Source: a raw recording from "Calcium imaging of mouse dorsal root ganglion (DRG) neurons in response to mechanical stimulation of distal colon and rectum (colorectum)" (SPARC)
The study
The authors remove mouse colorectum with its spinal nerves and DRGs still attached, stimulate the colorectum mechanically and then chemically, and image DRG neurons to learn which stimuli colorectal afferents respond to and in which ganglia they lie.

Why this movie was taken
It is one of many recordings collected across ganglia, animals and stimuli, not chosen for what it shows. It films a live L1 DRG of a female mouse (16.7 weeks, saline group) in widefield. VGLUT2 sensory neurons express GCaMP6f (brighter when calcium rises); only a small share serve the colon. The stimulus, read from the file name, is probably graded colorectal distension (15 to 60 mmHg); onset times are not recorded. Top: fluorescence, reduced in size. Bottom: same field, aligned, each spot's rise over its baseline relative to its surroundings (black none, white 4%), lightly smoothed in space and time. It hides whole-field changes; movement, focus shifts or debris can light it up, and rings or crescents are probably dust. 175 frames, 0 to 34.8 s, one kept in 12, so brief events can be missed. Scale not recorded; the record's frame rate does not fit this file.

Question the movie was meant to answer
Do any neurons in this ganglion change calcium during the recording, and if so which and when?

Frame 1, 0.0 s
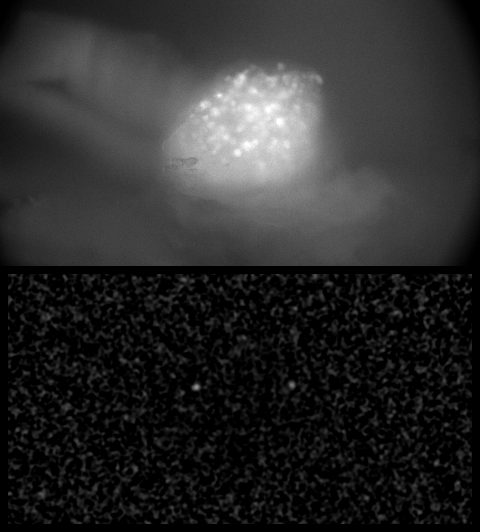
The L1 ganglion holds the cell bodies of spinal sensory neurons, including a small share whose peripheral axons reach the colorectum. Each soma sits on a T-shaped branch of an axon running from the organ to the spinal cord. When distension opens mechanosensitive channels in the gut wall endings, spikes travel up the axon; those that invade the soma open voltage-gated calcium channels, and GCaMP6f brightens within tens to hundreds of milliseconds, then fades more slowly as calcium is pumped out and buffered. The experiment asks which somata do this, probably during graded distension.

At the start the ganglion is mostly quiet. Dozens of round VGLUT2 neurons glow over a diffuse haze from deeper, out-of-focus cells, but this resting glow reflects indicator level, resting calcium and depth, so the brightest cells are not necessarily active. Only two soma-sized spots stand above their own baselines, one near the ganglion's tapered edge and one across the ganglion toward its opposite side. Both are probably neurons with raised calcium, either firing spontaneously or still recovering from earlier activity. Because they are already up in the first frame, their onset is unseen and cannot be tied to a stimulus; whether they decay smoothly will help separate calcium from a focus artefact.

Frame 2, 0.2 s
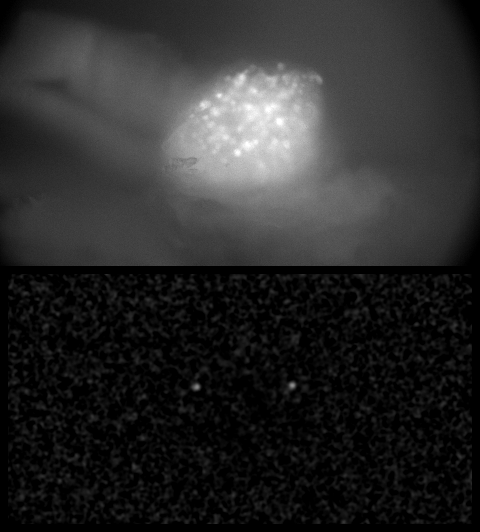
The same two neurons keep their calcium above baseline and no other soma joins them, so the ganglion's state is essentially unchanged. Both spots stay soma-sized, in place and about as strong as before. The one across the ganglion is perhaps slightly stronger, but by no more than the flicker between frames.

An interval of 0.2 s is too short to tell continued firing from slow recovery: calcium in a sensory neuron's large cell body usually takes longer than this to clear, and smoothing in time also blends neighbouring frames. That the signal persists argues against single-frame noise, but not against a slow focus shift. The fainter speckle around the two cells is a drop in image noise, not neurons falling silent. There is still no sign of a group of afferents being recruited together, as a distension step might do.

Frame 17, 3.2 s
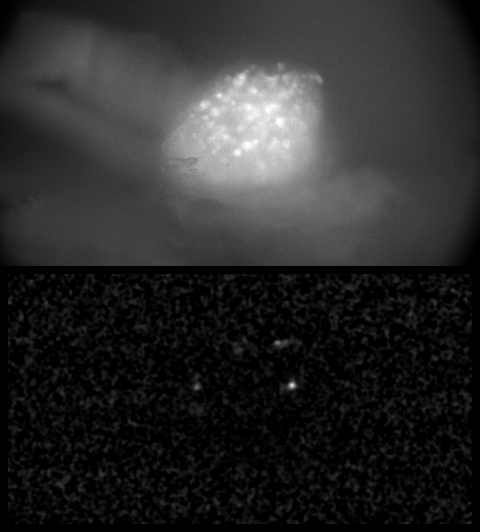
The two neurons that began with raised signals now part ways, which makes a shared focus shift a weaker explanation for both. The one across the ganglion climbs over about the first second and stays high, strongest near 2.6 s, still compact and soma-sized. A plateau like this suggests calcium entry is keeping pace with clearance, probably because the neuron is still firing. Its slight gain at 0.2 s, which I put down to flicker, now looks like the start of this rise. The neuron near the tapered edge loses more than half of its signal in about 1 s, as clearance after a burst could produce: in this kind of preparation, somatic GCaMP6f usually returns to baseline in 1 to 2 s (PMC6513768). It then wavers at roughly half its starting level instead of fading out, so it is probably still firing now and then.

By 3.2 s an elongated signal stands out among bright cells near the ganglion's upper margin, while an exposed soma just outside it darkens. Paired brightening and darkening is what a slight sideways movement of bright cells produces, so recruitment by distension is not shown.

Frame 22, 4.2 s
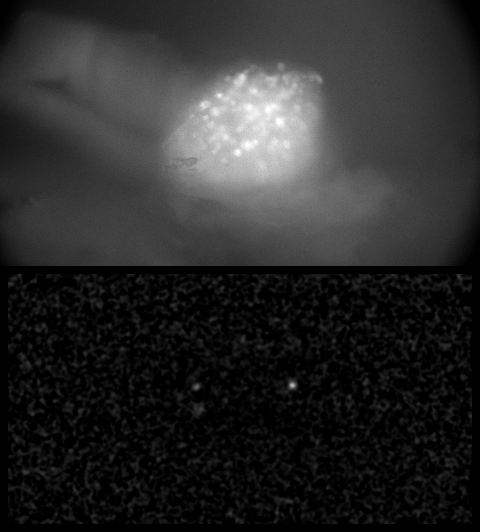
The neuron near the tapered edge raises its calcium again: its signal climbs from about 3.2 s, is nearly back to its starting level at 3.4 to 3.8 s, and eases by 4.2 s, always in one place. Recovery from a single burst cannot rise again, so a second short burst of firing is the likelier cause. The neuron across the ganglion stays clearly raised but has lost about a fifth of its strongest level, so its firing may have slowed a little.

The possible response at the upper margin lasts to 3.4 s, is weaker at 3.6 s and is gone by 3.8 s, without ever becoming a round soma. The exposed soma beside it darkens and then recovers over the same moments, and the whole ganglion slips sideways by about a hundredth of a soma's width at 3.4 to 3.6 s. Movement therefore explains this signal better than calcium. The same slip is far too small to light up the tapered-edge neuron. It could be the first sign of the colorectum pulling on its nerves, but no group of afferents is recruited with it.

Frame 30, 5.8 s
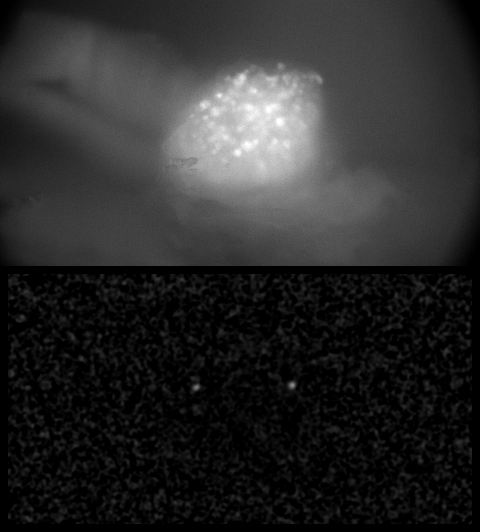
The neuron across the ganglion starts to lose its raised calcium. It stays high until about 5.0 s, then dims by 5.8 s to roughly 60% of its strongest level without moving or changing shape. Its firing has probably slowed, so that pumps and buffers now outpace calcium entry, although the cell is still too bright to call this the end of the response.

The neuron near the tapered edge goes the other way: weak at 4.6 to 4.8 s, it brightens steadily to 5.8 s. This is its second rise since the recording began, and each lasts about a second, so intermittent firing is the best explanation. A displacement is less likely, because the ganglion holds still through this rise.

The two cells changing in opposite directions argues against a shared stimulus step driving both. No other soma joins them, so distension recruitment remains unshown.

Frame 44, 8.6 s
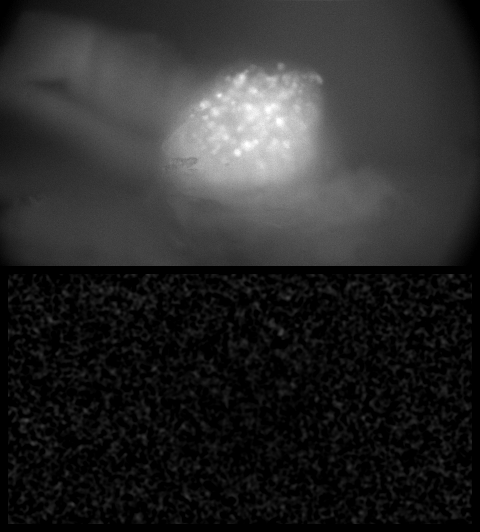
The neuron across the ganglion clears most of its calcium, continuing the decline that began after 5.0 s. Its signal fades steadily through 6.8 and 7.6 s with a time constant of nearly 3 s, always in the same place and soma-sized. By 8.6 s only about 15% of its strongest rise remains, hard to see by eye. This is slower than the 1 to 2 s usual for somatic GCaMP6f in this kind of preparation (PMC6513768), so the cell probably kept firing sparsely while pumps and mitochondria removed a large load. It remains the best candidate for a real response, though slow focus drift at that one cell is not fully excluded.

The neuron near the tapered edge fades from about 6.0 s, is faint by 6.6 to 7.0 s and lost by 8.6 s. A fall over about a second after a small load is compatible with calcium clearance.

The ganglion slips slightly back at about 8.1 s, some 4.5 s after its first slip. The faint speck at 8.6 s, on an exposed soma at the upper margin, follows that movement and is not a response. No distension recruitment is shown.

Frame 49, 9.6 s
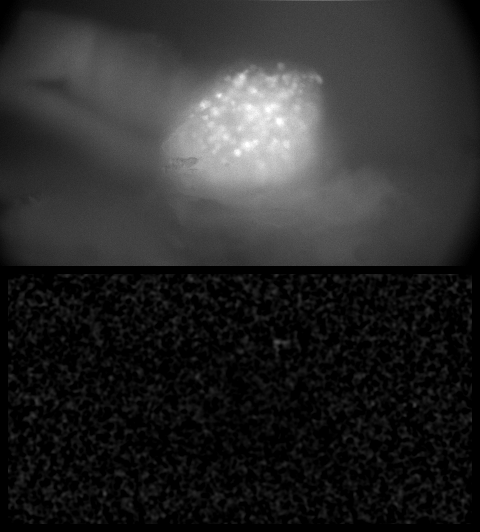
The ganglion stays quiet for most of this second. The neuron across the ganglion keeps a weak residue of its raised calcium, a little over a tenth of its strongest level, with no renewed rise. Its last calcium is being cleared slowly, or a few spikes still reach the soma. The neuron near the tapered edge is at baseline.

By 9.6 s a small signal appears slightly inside the upper margin, with a trace at 9.4 s. GCaMP6f can brighten this fast, but the signal is angular rather than a round soma, it lies where the short-lived signal at 3.2 s lay, and the exposed soma just outside it darkens at the same moment, as it did then. Two linked cells trading brightness in this way fits a slight movement of the margin much better than one or two afferents taking up calcium. No coordinated recruitment is visible.

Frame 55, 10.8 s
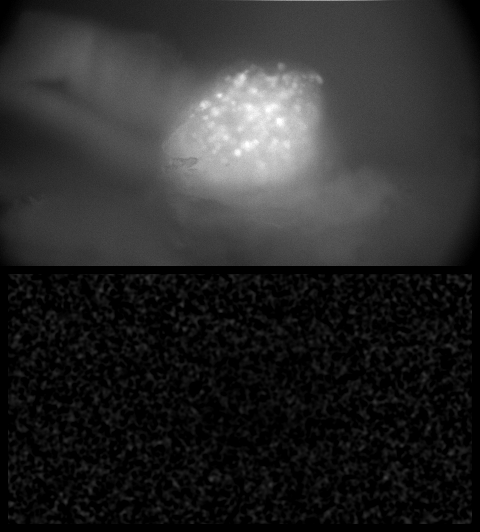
The ganglion falls back towards rest, and only the neuron across the ganglion still holds a weak residue of raised calcium, just above noise. The small signal inside the upper margin is already weaker at 9.8 s and lost by 10.0 s, so it lasted only about 0.4 s and never rounded into a soma. As it goes, the whole ganglion slips sideways at 9.7 to 9.8 s, as it did at about 3.5 s, so movement is its likely cause.

These slips are tiny, a few hundredths of a soma's width at most, but they may carry information. The first displacement lasted about 4.5 s before easing, and related experiments distend the colorectum in steps of 5 s (PMC6513768). A filling colorectum tugging on its nerves would produce this, so a second pressure step may have begun at 9.7 s. That is a guess, because no pressure is recorded. If it is right, the step recruits no detectable afferent here in its first second, although single spikes, deep cells or a rise shared by the whole field could go undetected.

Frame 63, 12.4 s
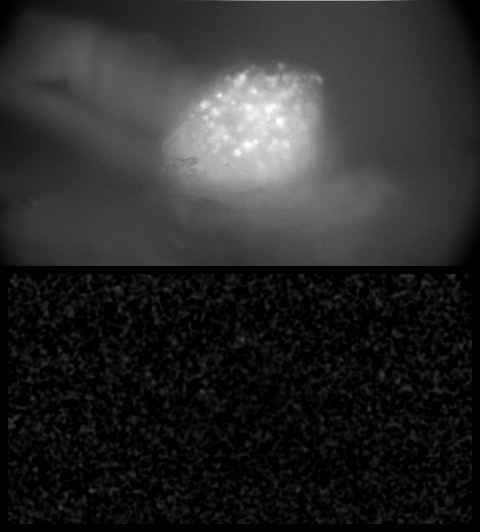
The ganglion stays close to rest through 12.4 s, with no neuron starting a new calcium rise. The neuron across the ganglion loses the last of its residue only at about 12.5 s, so its early activity was one long episode with a slow tail, although its start was not recorded. The cell near the tapered edge remains at baseline.

A very faint, diffuse patch among the bright cells at the upper margin is a little easier to see at 12.2 and 12.4 s, but it has been present at about the same level since the beginning. Such a steady, unfocused excess looks more like slow drift in focus than firing.

The ganglion has held its displaced position since about 9.7 s. If that marks a pressure step, it has not recruited a detectable group of afferents here, which would not be surprising given how few of these neurons serve the colon.

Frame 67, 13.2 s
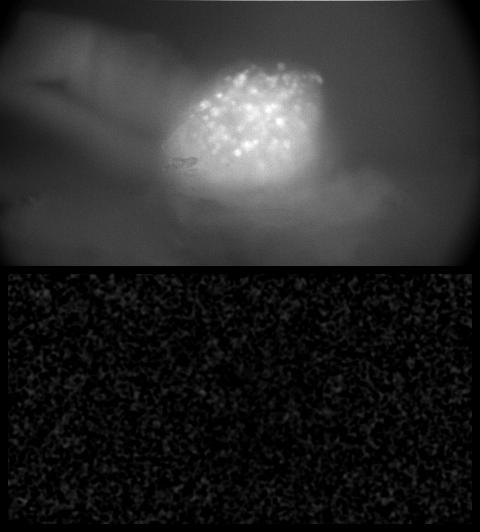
The ganglion stays at rest through 13.2 s, and no neuron raises its calcium clearly above baseline. The neuron across the ganglion is now at baseline too. The faint patch among the upper-margin cells persists at the same low level, without strengthening or rounding into a soma, so it does not count as a response.

Beside the neuron near the tapered edge, a small weak speck is perceptible at about 13.0 s. It has built up very slowly since about 9 s and does not coincide with the neuron itself, so a second cell with slightly raised calcium or a slow local change of focus could cause it.

The ganglion remains in its displaced position. If a distension step is under way, it is probably driving too few spikes into these somata to detect, or the colon-serving cells lie elsewhere or too deep.

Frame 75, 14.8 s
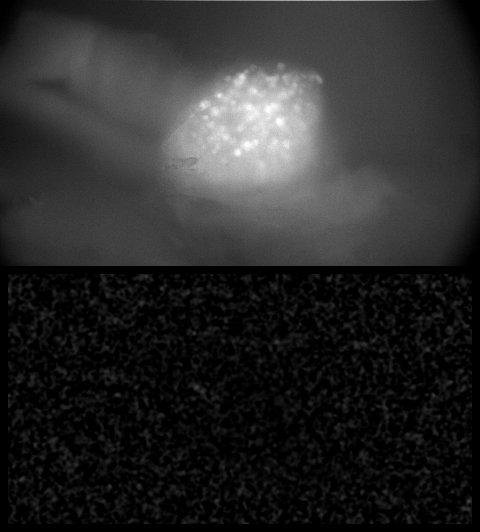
The neuron near the tapered edge begins to take up calcium again at the end of this interval. Its site, beside the outermost bright somata on the ganglion's flank, is at baseline at 14.2 s and clearly above noise by 14.8 s, exactly where this neuron glowed at the start. A few spikes adding calcium to one soma would look like this, but steady growth into a soma-sized spot is still needed to call it a response. The fainter speck at 13.8 to 14.0 s is a different, adjoining spot, the slow one already present at 13.0 s.

The ganglion eases back from its displaced position at 14.6 to 14.8 s, after about 5 s, the length of one pressure step in related experiments. The neuron's rise starts as that step would be ending, so it is not an obvious response to rising pressure. The neuron across the ganglion stays at baseline, and no group of afferents is recruited.

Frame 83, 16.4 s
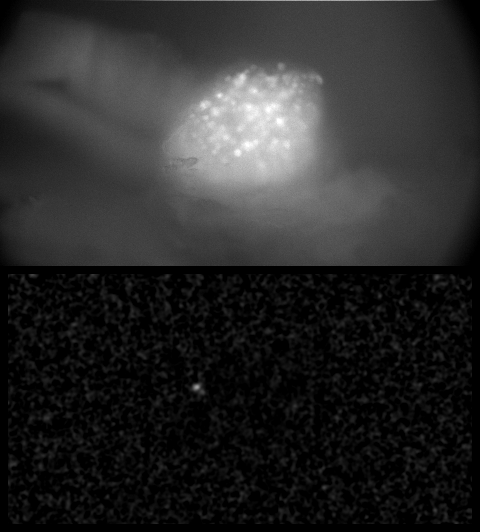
The neuron near the tapered edge now raises its calcium clearly above baseline. Its signal strengthens steadily from 14.8 s to a compact, soma-sized spot by 15.4 s, is strongest at 16.2 s and slightly lower at 16.4 s. It occupies the same place as this cell's early activity, so one neuron has become active again after about seven quiet seconds.

A single spike should brighten GCaMP6f faster than this climb of well over a second. Calcium adding up over a train of spikes fits better, and in this kind of preparation transients do add up once firing exceeds about one spike every 2 s (PMC6513768). Neighbouring bright somata stay quiet and the site lacks the sharp edges that would let small movements mimic a rise this large, so a local focus change is the main alternative left.

The ganglion slips sideways again at 16.1 s, perhaps a third pressure step. The neuron was already rising a second and a half earlier, so that step did not start it. A faint patch near the upper margin at 16.0 to 16.2 s, again with a darkened neighbour, fits movement.

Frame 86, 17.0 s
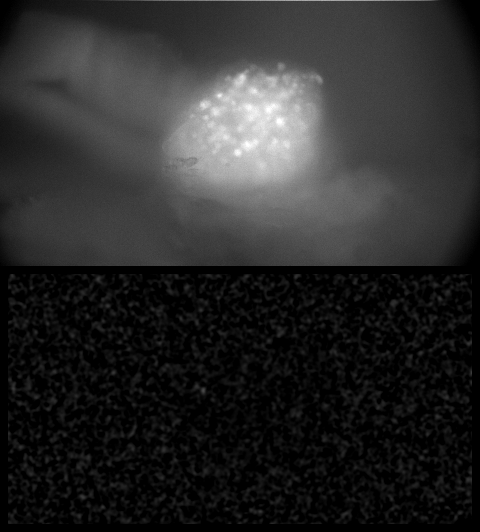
The neuron near the tapered edge loses its raised calcium almost as soon as it peaked. It is still distinct at 16.6 s, much weaker at 16.8 s and close to noise by 17.0 s. The spike train has probably stopped and a modest load was cleared. The fall takes about 0.8 s, a little quicker than the 1 to 2 s usual for these somata (PMC6513768) but not too fast for calcium; the neuron across the ganglion, which took several seconds, may have carried a larger load or kept firing. The fainter spot left just beside the cell is the slow neighbour that was there before this episode began, so it does not show that the neuron shifted.

The ganglion had moved by only about a hundredth or two of a soma's width at 16.1 to 16.2 s and is still while the signal falls, so movement is a poor explanation. At the upper margin the exposed soma brightens at 16.6 s while its neighbours darken, the reverse of the pattern at 16.2 s, as a settling shift would leave. No group of afferents is recruited.

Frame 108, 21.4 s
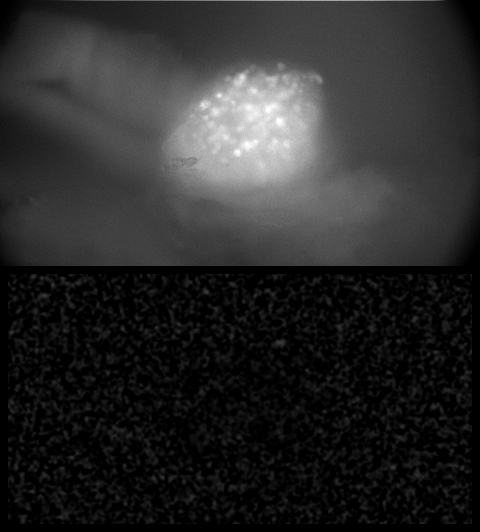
The neuron near the tapered edge goes through another calcium episode. It reaches noise at 17.6 s, is rising again by 18.0 s, holds a modest level from 18.6 s, is strongest at 19.6 to 19.8 s and is lost by about 20.8 s. Recurrence in one soma-sized place makes chance noise unlikely, and a rise over nearly 2 s followed by a fall over about 1 s is what an intermittent spike train and ordinary clearance would give. The ganglion barely moves during the episode and neighbouring cells do not change with it, so movement is a weaker explanation; a local focus change at this one cell is not fully excluded.

The whole episode falls inside the displaced period that began at 16.1 s and ends at about 21.1 s, so it could be driven by a third pressure step. However, the cell's previous episode began as the preceding displacement was ending, so a consistent link is not shown.

The rest of the ganglion stays quiet. A faint patch among the upper-margin cells at 21.4 s follows the ganglion's small slip and does not count.

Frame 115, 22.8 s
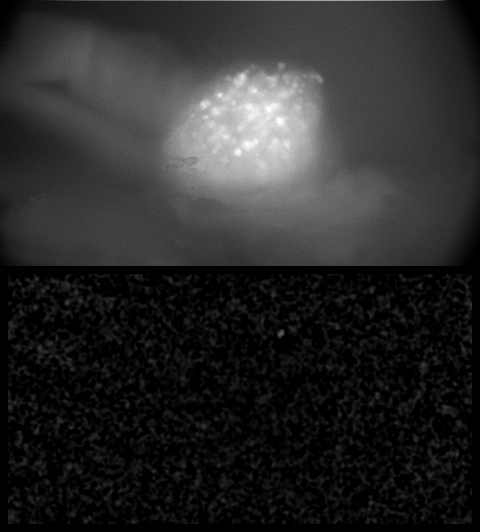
The ganglion is abruptly pulled out of place at 22.8 s, by about a twentieth of a soma's width, its largest movement so far. At that moment a small spot appears at a bright soma protruding from the upper margin, absent at 22.6 s and distinct at 22.8 s, with a dark patch on the cells just inside it. Both the timing and the paired dark patch point to movement of this exposed cell, not to a spike burst. The jump comes about 6.5 s after the previous outward slip, so it may be the start of a fourth, stronger pressure step pulling on the nerves; that remains an inference.

A weak spot builds at the tapered end, inside the ganglion beside the debris, from about 21.6 s and is clearest at 22.4 to 22.6 s. Because it starts before the jump, the jump cannot have caused it, but it is too diffuse to count as a response. The neuron near the tapered edge and the neuron across the ganglion are at baseline; no group is recruited.

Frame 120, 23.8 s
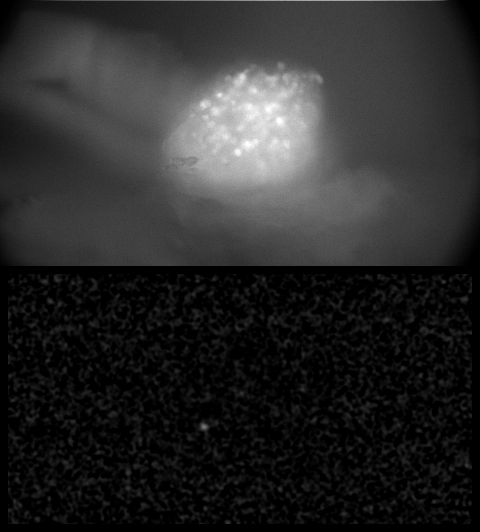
One spot at the tapered end builds into the clearest signal of this interval. It dims briefly at 23.0 s, then climbs from 23.4 s to a compact point at 23.8 s, in the same place as the weaker spot at 22.4 to 22.6 s. A neuron adding up calcium over a few spikes could rise like this, and the rise comes within a second of the jump that may mark a pressure step. Against that, no distinct bright soma lies beneath it, the weaker spot came before the jump, and drifting debris lies close by. The ganglion's movement alone would hardly change the brightness here, since the tissue is nearly even. A slow fade in place would favour calcium.

The small signal on the soma protruding from the upper margin holds at 23.0 s, weakens at 23.2 to 23.4 s and is lost by 23.8 s, while the ganglion stays in its new position. It appeared with the jump and never grew to soma size, so movement explains it. The other cells stay at baseline, and no group of afferents is recruited.

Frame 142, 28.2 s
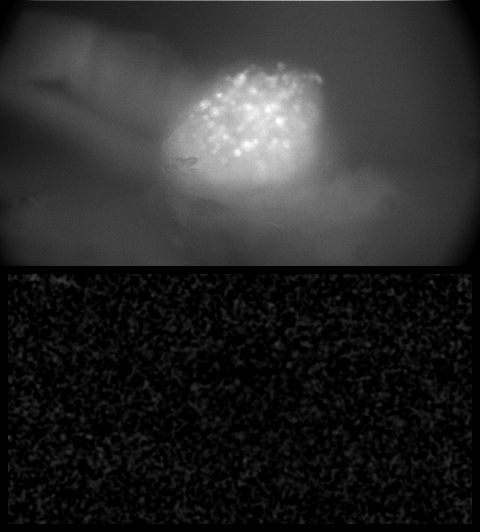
The neuron near the tapered edge goes through another calcium episode. It rises from about 25.4 s, is compact and near its strongest at 26.0 to 27.0 s, drops by 27.4 s and then lingers faintly to 28.2 s, always in the place of its earlier episodes. Holding a modest level for more than a second fits a short train of spikes, and the ganglion is still throughout, so movement does not explain it. The rise begins about 2.5 s into the displaced period, so any link to pressure is loose.

The spot at the tapered end is strongest at 24.0 s, fades over about a second and returns weakly at 26.6 s. A fade in place is what a neuron would show, but with no clear soma beneath it and debris alongside, it stays undecided.

The ganglion springs back at 27.6 s, 4.8 s after its jump, close to the 5 s of a pressure step. A short signal then flashes among the upper-margin cells at 27.8 to 28.0 s, where such flashes have accompanied earlier slips. It is movement. No group of afferents is recruited.

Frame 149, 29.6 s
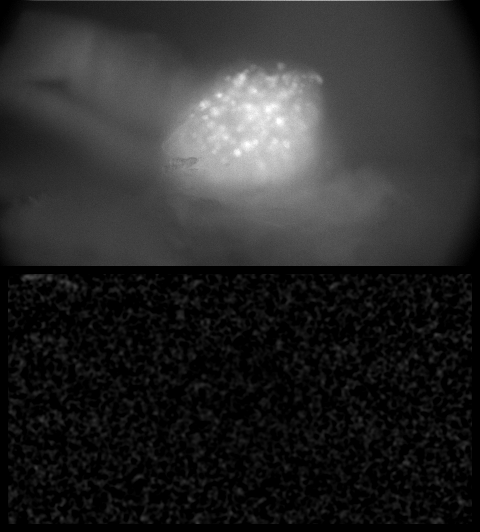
The ganglion stays close to rest through 29.6 s. Only the neuron near the tapered edge keeps a faint excess, left over from its last episode and barely above noise, which a few spikes or slow clearance would explain; it does not start another episode. The neuron across the ganglion has now been at baseline for about 17 s, so its early activity remains a single episode within this recording.

The only signal that builds lies well outside the ganglion, along the edge of the pale, band-like tissue, where a faint streak is already present at 28.2 s and strengthens from 29.2 to 29.6 s. No sensory somata are expected there, and a streak along an edge fits slight tissue movement or imperfect alignment near the image border better than calcium. The ganglion itself holds still, so the streak says nothing about its neurons. If the displaced period that ended at 27.6 s was a pressure step, no afferents fire clearly after its release so far.

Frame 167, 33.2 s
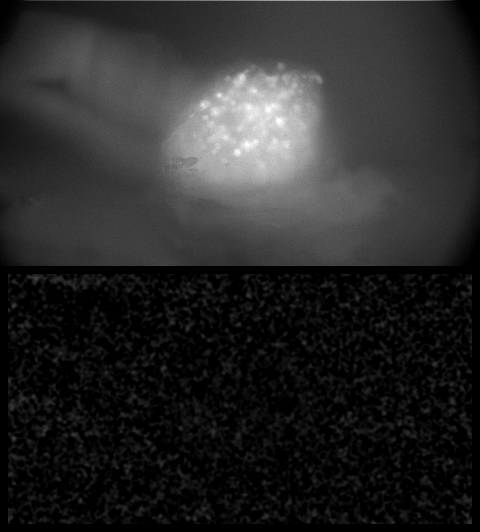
The neuron near the tapered edge has one more small calcium episode. It rises from about 30.8 s, forms a compact spot at 31.4 to 31.8 s and is lost by 32.2 s, in the same place as before. It is weaker than the earlier episodes but clearly above noise and lasts over a second, as a few spikes would give. It comes about 3 s after the ganglion's last displacement ended, so this cell can fire when no pull on the tissue is apparent. The neuron across the ganglion stays at baseline, and no group of afferents is recruited.

Outside the ganglion, the streak along the band-like tissue persists through 32.6 s and is weaker by 33.2 s; with no sensory somata expected there, it still fits drift or alignment error.

At 33.2 s the whole field dims at once, the ganglion by a little over 1% and the tissue and bath around it by 2 to 3%. Because tissue without neurons dims as well, this is an optical or mechanical change in the preparation, not a fall in calcium.

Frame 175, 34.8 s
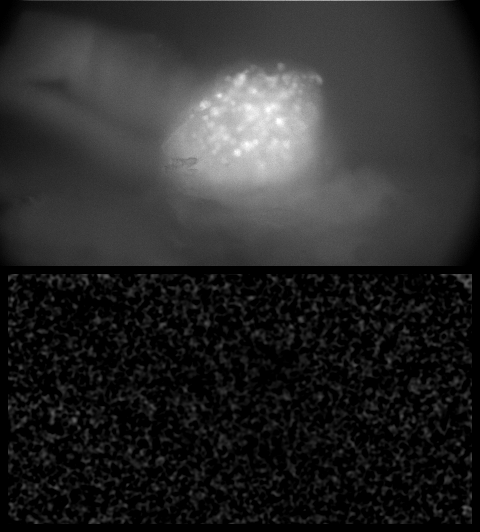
The ganglion ends the recording at rest: no neuron shows a sustained, soma-sized calcium rise, and no group of afferents is recruited. The field stays dimmer after its drop at 33.2 s and recovers only slightly, and the ganglion is briefly displaced, most at 33.8 s, in the direction opposite to its large jump at 22.8 s. A faint arc appears at the far corner of the upper margin around 34.0 to 34.2 s, during this displacement. It follows the curved bright edge there instead of filling a round cell body, so movement explains it. The stronger speckle at 34.8 s covers tissue with and without neurons, so it is noise, probably because smoothing has fewer frames to average at the end.

Over the whole recording, the neuron across the ganglion is the clearest case of real activity, with a plateau, a fade over several seconds and then about 22 s of quiet. The neuron near the tapered edge probably fired in repeated short episodes. If the ganglion's four displacements mark pressure steps, neither cell followed them closely, and none brought in a group of afferents.

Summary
Spinal sensory neurons in this L1 ganglion carry spikes from organ endings toward the spinal cord. Spikes that invade the soma admit calcium, which GCaMP6f reports, and pumps and buffers then clear it. The neuron across the ganglion was already raised at 0.0 s, peaked near 2.6 s, stayed high until about 5.0 s, then faded with a time constant of nearly 3 s, leaving a faint residue until about 12.5 s. The neuron near the tapered edge, on the flank, was raised at 0.0 s, rose again at 3.6 and 5.8 s, and had further episodes at about 14.6 to 17, 18 to 20.6, 25.4 to 27.4 and 31 to 32 s. Brief upper-margin signals were movement. No group of neurons was recruited together. A dimming at 33.2 s covered the whole field, so it was not calcium.

The ganglion shifted slightly four times, at about 3.5 to 8.1, 9.7 to 14.7, 16.1 to 21.1 and 22.7 to 27.6 s. A second distension recording of this ganglion shows the same four-step pattern and two shear recordings do not, so these shifts probably mark 5 s pressure steps like those in related work (PMC6513768).

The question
Yes, probably two neurons. The one across the ganglion is the clearest, but it was active before the first inferred step and fell during it, so that step did not start it. The tapered-edge neuron changed repeatedly between 0 and 32 s, sometimes within a step, sometimes between or after steps, and was silent through most of the second; its activity does not follow pressure. A spot at the tapered end, strongest at 24.0 s, is undecided. No cell can be called colonic or distension-driven. Kept frames, a relative display and widefield depth could hide brief, shared or deep responses.

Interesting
1. The tapered-edge neuron switches on repeatedly while its neighbours stay quiet. The measured shifts are far too small to produce its signal, and the same spot brightens more strongly, with a long plateau, in the second distension recording at another focal setting, but not in the two shear recordings. I am fairly confident it is calcium; a link to distension is a guess. Repeating with recorded pressure, then with lidocaine on the nerve, would test it.

2. The ganglion's own movement may serve as a stimulus clock (moderate confidence). The last shift is the largest, as the highest pressure would give. A synchronised pressure trace would confirm it. The same shifts light up exposed cells at the upper margin, a trap for automatic detection.

3. The best responder does not coincide with one of the brightest resting somata. Its low glow could reflect depth, indicator level or low resting calcium (moderate confidence in the location). Confocal imaging with colonic retrograde tracing would show its depth and target.

